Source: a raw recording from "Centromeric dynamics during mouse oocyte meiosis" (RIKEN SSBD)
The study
Confocal time-lapses of mouse oocytes in meiosis, following SUMO, PIAS ligases, Sgo2 and PP2A at centromeres, and centromeric cohesion.

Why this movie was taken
It is one of a set of recordings of tagged SUMO2, SUMO3 and UBC9 (the SUMO-conjugating enzyme). Going by the folder name, this oocyte expresses SUMO3 in its non-conjugatable (ga) form; other oocytes express conjugatable (gg) forms, so this is probably a comparison for them. Green is the tagged SUMO. Magenta is not named for this set and is probably H2B-mCherry (chromosomes). Single panel, maximum projection of 10 planes 2.7 µm apart, so depth is lost; 0.085 µm per pixel, 30 µm field. 15 frames, about 9.41 min apart, 0 to 131.7 min from the first frame. The meiotic stage at the start is not recorded. It is one of two recordings in the session, probably consecutive parts. Whole-field jumps are probably the microscope re-centring. Smoothed, gamma 0.8, one fixed contrast per channel for this movie alone, so a weak channel can show mostly background; bleaching is uncorrected. It was not chosen for what it shows and may be uneventful.
Question the movie was meant to answer (inferred): where is non-conjugatable SUMO3 relative to the chromosomes, and does its distribution or level change over time?

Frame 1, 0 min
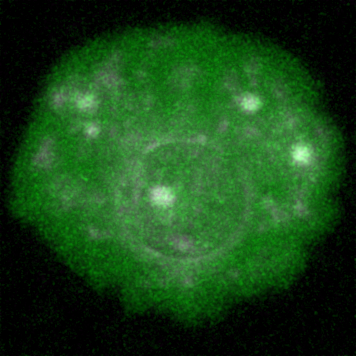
This is the nucleus of a mouse oocyte, the germinal vesicle, still in prophase I. A fully grown oocyte is about 70–80 µm wide, so the roughly 28 µm body here fits the nucleus, with cytoplasm around it almost free of signal. Inside, a rim about 11 µm across most likely marks chromatin wrapped around the large, compact nucleolus. Fainter patches, probably H2B, are chromatin not yet condensed into bivalents.

SUMO3 is normally attached to target lysines through its C-terminal diglycine, by UBC9 with ligases such as PIAS. The ga form should lack that attachment, so it can show where SUMO3 goes by diffusion, import and noncovalent binding to SUMO-interacting motifs. When CDK1 activity rises, the envelope breaks down and chromosomes condense, so the experiment can test whether unconjugated SUMO3 stays nuclear or follows chromosomes.

At present the envelope appears intact, because SUMO3-ga fills the nucleus and falls sharply at its edge. Its dents may be ordinary folding or early preparation for breakdown. A few foci 1–2 µm wide are rich in both signals, perhaps chromocentres or chromatin-associated nuclear bodies binding SUMO noncovalently, though residual conjugation or channel bleed-through could contribute.

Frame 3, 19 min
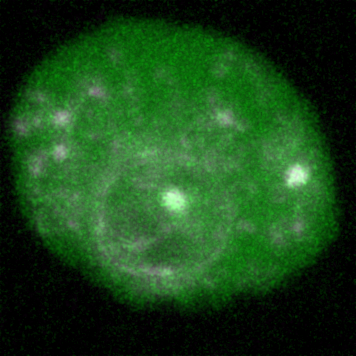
The germinal vesicle is still intact and in prophase, but it is being reshaped and its contents stirred. SUMO3-ga remains concentrated inside a sharp nuclear border, with no sign of leakage into the cytoplasm. The dents of the first frame, about 1 µm deep, have shallowed, which weakens the idea that they were early breakdown. In fully grown mouse oocytes, actin-driven stirring of the cytoplasm makes the envelope fluctuate and moves bodies inside the nucleus (PMC9424315), and probably does so here.

The nucleolus ends about 2 µm closer to the nuclear edge, and the SUMO-rich focus projected over it changes place relative to its rim, so the nuclear contents rotate or drift. A patch poor in both SUMO3 and H2B now shows within the rim. Part of the nucleolus may hold less SUMO3, but the rest of the ring is as bright as its surroundings, and a maximum projection cannot show whether the nucleolar interior excludes it.

Two foci stay bright in SUMO3, while one between them and one on the opposite side fade, the latter keeping H2B signal. SUMO3-ga may be leaving these sites, as loose noncovalent binding would allow, but movement in depth could also dim them. The chromatin has not visibly condensed into bivalents.

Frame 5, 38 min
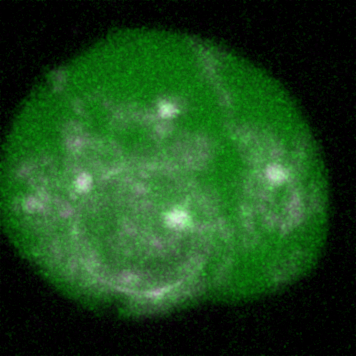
The germinal vesicle is still in prophase, but its chromatin is drawing together while the contents turn and the envelope flexes. H2B gathers towards the nucleolus and into fewer masses, leaving chromatin-poor gaps inside the nucleus, including a clear lane beside the perinucleolar mass by 38 min; such gaps were almost absent at first. This is probably the start of the condensation that precedes breakdown. An H2B-marked strand, a stretch of chromatin, now runs from the nuclear edge across a cleared region, but no compact bivalents are visible.

Relative to the focus over the nucleolus, the other three bright foci shift in the same rotational sense, by roughly 11–35°. That points to partly coordinated rotation of nucleoplasm and chromatin rather than independent wandering, although the unequal angles also suggest tilt in depth or local movement. The envelope folds inward by about 1 µm beside the nucleolus at 28 min, and a small notch remains at 38 min. This fits forces from the cytoplasm, probably actin-driven, better than progressive breakdown.

The two foci that had faded brighten again in SUMO3, weakening my suggestion that SUMO3-ga was leaving them; movement in depth is likelier. SUMO3-ga remains retained in the nucleus and enriched at some H2B-rich sites.

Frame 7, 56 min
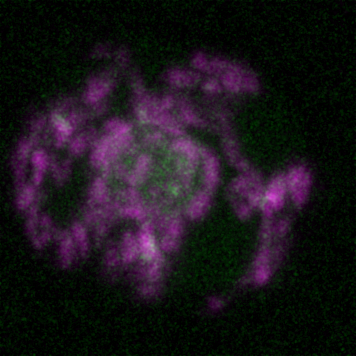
The oocyte has undergone germinal vesicle breakdown, resuming meiosis I, probably as CDK1 activity drove disassembly of the lamina and pore complexes. At 47 min the envelope was indented but still sealed: SUMO3-ga in the nucleoplasm had risen by roughly a fifth since 38 min, with none appearing outside. By 56 min the nucleoplasm has lost most of its SUMO3-ga and the surrounding cytoplasm has brightened, so release began less than about 9 min earlier. This fits diffusion of unattached SUMO3-ga into a cytoplasm probably some 20 times larger; bleaching could not brighten the cytoplasm. Dispersal is incomplete, because the former nuclear space is still visibly richer than its surroundings.

H2B shows that chromatin was already clumping at 47 min, around the nucleolus and at the nuclear edge with cleared lanes between. It now forms thicker cords and clumps, as condensation continues. Individual bivalents are not yet resolved.

SUMO3-ga persists most strongly inside the nucleolar ring, at about half the level the nucleoplasm had before breakdown, and more faintly at a few chromatin sites, perhaps the former chromocentre-like foci. The nucleolus therefore does contain SUMO3-ga and releases it slowly, either by weak binding or by trapping in its dense material. The chromatin residues suggest noncovalent binding, though residual conjugation or bleed-through remains possible.

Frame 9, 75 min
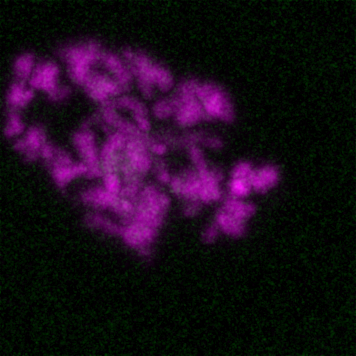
Chromosome condensation is now clear and the nucleolus has probably come apart, so the oocyte is moving into prometaphase I. The chromatin drew inward between 56 and 66 min, the area it spans shrinking by about a quarter as cords that had lined the nuclear edge moved towards the centre; there is no further contraction by 75 min. Collapse of the former nuclear space probably carried them. The roughly 10–11 µm perinucleolar ring had given way to a smaller central mass by 66 min, probably as CDK1 activity dispersed the nucleolus and its chromatin fell inward.

The H2B cords have become brighter, separate clumps, many about 2–3 µm wide, some joined by thin bridges. These are probably single bivalents or small groups, though the 20 expected in mouse cannot be counted.

SUMO3-ga is being lost from its last sites. At 66 min it lingered in the central mass and a few clumps, and faintly in the shrunken nuclear space; by 75 min that space matches the cytoplasm, leaving a haze that is strongest over the central mass. Because H2B brightened as this signal fell, bleed-through cannot explain most of the earlier foci, and weak, reversible binding fits better.

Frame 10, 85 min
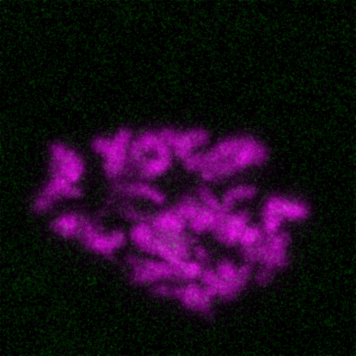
The condensing chromosomes are being turned and rearranged as the oocyte moves through early prometaphase I. Part of the whole group's displacement could be microscope re-centring, but re-centring cannot explain the unequal movements: clumps on the former upper-left side shift about 3–5 µm farther than those at the lower right, so the group turns by roughly 14° in projection. Its outline, about 23 by 16 µm, becomes only slightly smaller, so this is reorientation more than further gathering. Tilt in depth could add to it. In mouse oocytes, spindle microtubules assemble around the chromosomes rapidly after breakdown, without the compact actin-driven chromosome clustering of human and pig oocytes (PMC10014578), so microtubules are the likelier drivers; neither filament is labelled here.

Condensation continues: H2B forms crisper rods and bent bodies, and one ring-shaped clump tightens from about 5 to 4 µm. It may be a bivalent held by two crossovers, or several overlapping ones. No metaphase plate has formed.

SUMO3-ga stays near background, with a trace over the central mass and no paired centromeric foci, so any remaining binding is weak or below detection.

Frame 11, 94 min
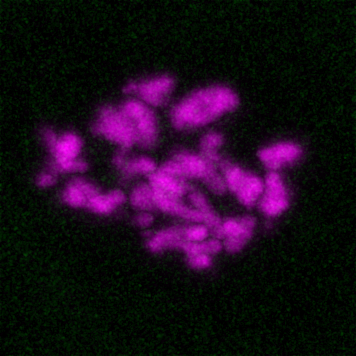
The chromosome group keeps turning and individuals are separating as condensation proceeds in early prometaphase I. Beyond a shared shift of about 3 µm, which may be re-centring, clumps on opposite flanks move in opposite directions by about 1.5 µm, a turn of roughly 9° in projection. The uppermost clumps move nearly 3 µm sideways in the same rotational sense and also outward, so local forces or tilt in depth are added to the rotation. Growing microtubules probably push and pull on the arms, with actin possible too; neither is labelled.

The large oval H2B clump has detached from its neighbour and become more compact, and the hooked clump is almost split in two. The ring's opening has disappeared, which makes overlapping bivalents or a change of tilt likelier than one bivalent steadily tightening. The group's outline stays about 23 by 16 µm, chromatin still occupies the centre, and no plate has formed.

SUMO3-ga shows no recruitment to chromosomes: the trace over the central chromatin has faded further, to a faint excess that bleed-through from H2B could explain.

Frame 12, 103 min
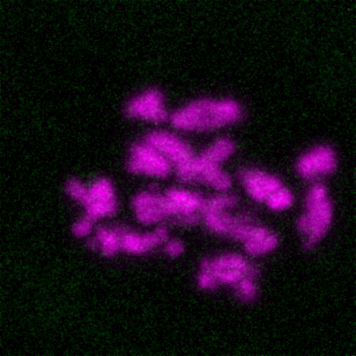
The chromosomes continue to disentangle and turn in early prometaphase I, roughly 50 min after envelope breakdown. Beyond a shared shift of about 3 µm, which may be re-centring, the two flanks move in opposite directions, turning the group by about 10° in projection. The turn is not rigid: the large oval clump tilts the other way, and the uppermost clumps lag by about 2–3 µm. This suggests forces acting on individual chromosomes as well as on the group, probably from growing microtubules, although tilt in depth could contribute.

The central mass, last trace of the perinucleolar chromatin, has opened into distinct bodies, including an X-shaped one, while the broad clump beside it shows a cleft between two parallel parts. Continued condensation and microtubule pushing could both separate bivalents this way, but overlap still prevents counting. The group stays about 23 µm long, with no plate.

SUMO3-ga remains near background, so the sharper chromosomes reveal no centromeric enrichment.

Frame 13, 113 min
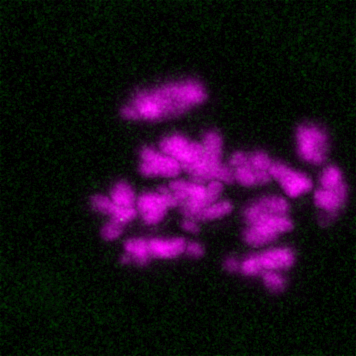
The chromosomes are still turning and being repacked in early prometaphase I, about an hour after envelope breakdown. Beyond a shared shift that may be re-centring, the two flanks move in opposite directions, a turn of roughly 10° in projection. The uppermost and lowermost clumps diverge more, so the movement is again not rigid, as expected if probably growing microtubules act on individual bivalents as well as on the group.

The long strand through the lower centre has given way to a broad clump with a faint cleft, and a four-lobed body about 3.5 µm wide has appeared beside it. The strand was probably overlapping bivalents that shifted or tilted. The two uppermost bodies now form one rod about 7 µm long, more likely through overlap in depth than joining. The group remains about 22 µm long, with no plate.

SUMO3-ga stays near background; a single-pixel speck on the hooked clump is probably noise, not centromeric recruitment.

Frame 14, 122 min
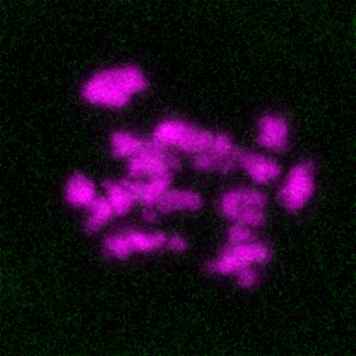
The chromosomes are still being repositioned one by one in early prometaphase I, roughly 70 min after envelope breakdown. Beyond a shared shift of about 2.5 µm, which may be re-centring, the upper clumps slide past the lower ones by about 1–2 µm. The flanks show no matching opposite movement, so this interval looks more like shear or local movement than the group turning. Microtubules probably push and pull bivalents along different paths, though tilt in depth could contribute.

The hooked clump appears to have resolved into a compact oval and a short rod, and the broad lower clump into a squarish body and a smaller piece beside the lowest rod. The four-lobed body has merged with its neighbours in projection. The uppermost rod shortens from about 7 to 5.5 µm while thickening and brightening, supporting two overlapping bodies. The group is about 23 µm long, with no plate.

SUMO3-ga stays near background; the speck on the hooked clump did not persist, as expected of noise.

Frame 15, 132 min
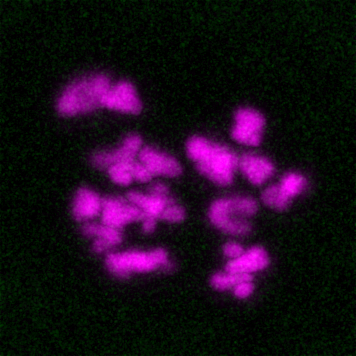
The bivalents are still being moved individually in early prometaphase I, roughly 80 min after envelope breakdown, and the overlapping central chromatin has now opened up. The chain of clumps across the upper centre has parted into a left cluster and a compact, brighter body about 4–5 µm long, so a chromosome-free lane now separates left and right groups. Microtubules growing between chromosomes could push them outward like this; in other mouse oocytes, bivalents move over the surface of the round young spindle to a belt around its future equator (PMC12457643), but this projection cannot show one.

Turning has resumed modestly, about 5°, while the upper-right clump moves about 2 µm, more than its neighbours. The squarish body now looks C-shaped, probably a bent or ring-like bivalent seen at a new tilt, and the uppermost rod lengthens to about 7 µm with a notch, strengthening the two-body reading. The group has spread slightly, to about 24 µm, with no plate.

SUMO3-ga remains near background: after its nuclear retention and release at breakdown, no chromosomal or centromeric recruitment has become detectable.

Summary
The oocyte begins in prophase I, with its germinal vesicle holding SUMO3-ga, partly decondensed chromatin and a large nucleolus. From 0 to 38 min the envelope flexes and the contents partly rotate, probably driven by cytoplasmic actin. Chromatin meanwhile draws together and leaves cleared lanes (28–47 min), so condensation probably starts before breakdown. The envelope still retains SUMO3-ga at 47 min. By 56 min it has lost that barrier, and most of the nuclear pool has dispersed into the cytoplasm. CDK1 activity probably drives this breakdown, as known from other oocytes.

The chromatin contracts inward between 56 and 66 min as the perinucleolar ring collapses, and its H2B-marked cords become separate clumps by 75 min. From 85 to 132 min the chromosomes turn, slide and disentangle individually, probably pushed by growing microtubules, and a chromosome-free lane separates two groups by 132 min. The group stays 22–24 µm long without a metaphase plate, so the oocyte is still in early prometaphase I when the movie ends. Neither anaphase nor polar body extrusion occurs.

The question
The movie answers this partly. SUMO3-ga fills the intact nucleus and is enriched at several H2B-rich foci (0–47 min). Its nucleoplasmic level rises slowly, then by about a fifth between 38 and 47 min, and falls abruptly by 56 min while the cytoplasm brightens. The former nuclear space is still slightly richer at 56–66 min and matches the cytoplasm by 75 min. Signal remains in the nucleolar region and at a few chromatin sites at 56 min, dwindles through 66–75 min, and is near background from 85 to 132 min, without visible centromeric recruitment. The brightening cytoplasm favours dilution over bleaching or degradation, but total cellular SUMO3-ga was not measured. Weak binding could lie below the fixed contrast, and the faint excess over chromosomes could be bleed-through. Conjugatable SUMO2 and SUMO3 in other oocytes of this set also show no clear paired centromeric foci in prometaphase I at this contrast, so the missing foci here cannot be assigned to the lack of conjugation.

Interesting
1. SUMO3-ga concentrates at a few chromatin-associated foci before breakdown. Noncovalent binding to SUMO-interacting motifs at chromocentres or nuclear bodies is plausible. I am confident of the foci, which recur in another SUMO3-ga oocyte, but only moderately of the binding. Photobleaching recovery, a SUMO3-ga mutant unable to bind these motifs, and satellite-DNA or Daxx/ATRX labelling would test it.

2. SUMO3-ga outlasts the nucleoplasmic pool within the nucleolar ring at 56 min and fades as the ring collapses. Another SUMO3-ga oocyte and one with conjugatable SUMO2 do the same, so the retention need not depend on conjugation. Nucleolar material may briefly bind or trap SUMO while disassembling. I am fairly confident of the retention, less so of its cause. Single-plane imaging at one-minute intervals with a nucleolar marker and an inert fluorescent protein would distinguish binding or trapping from slow diffusion.

3. Chromosomes turn by roughly 6–14° per interval between 75 and 113 min, with individuals moving differently, then part into two groups. Early spindle assembly may combine collective and local forces. I am fairly confident of uneven movement, less so of true rotation, because tilt could contribute. Three-dimensional tracking with labelled microtubules, plus nocodazole or actin inhibition after breakdown, would separate these causes.

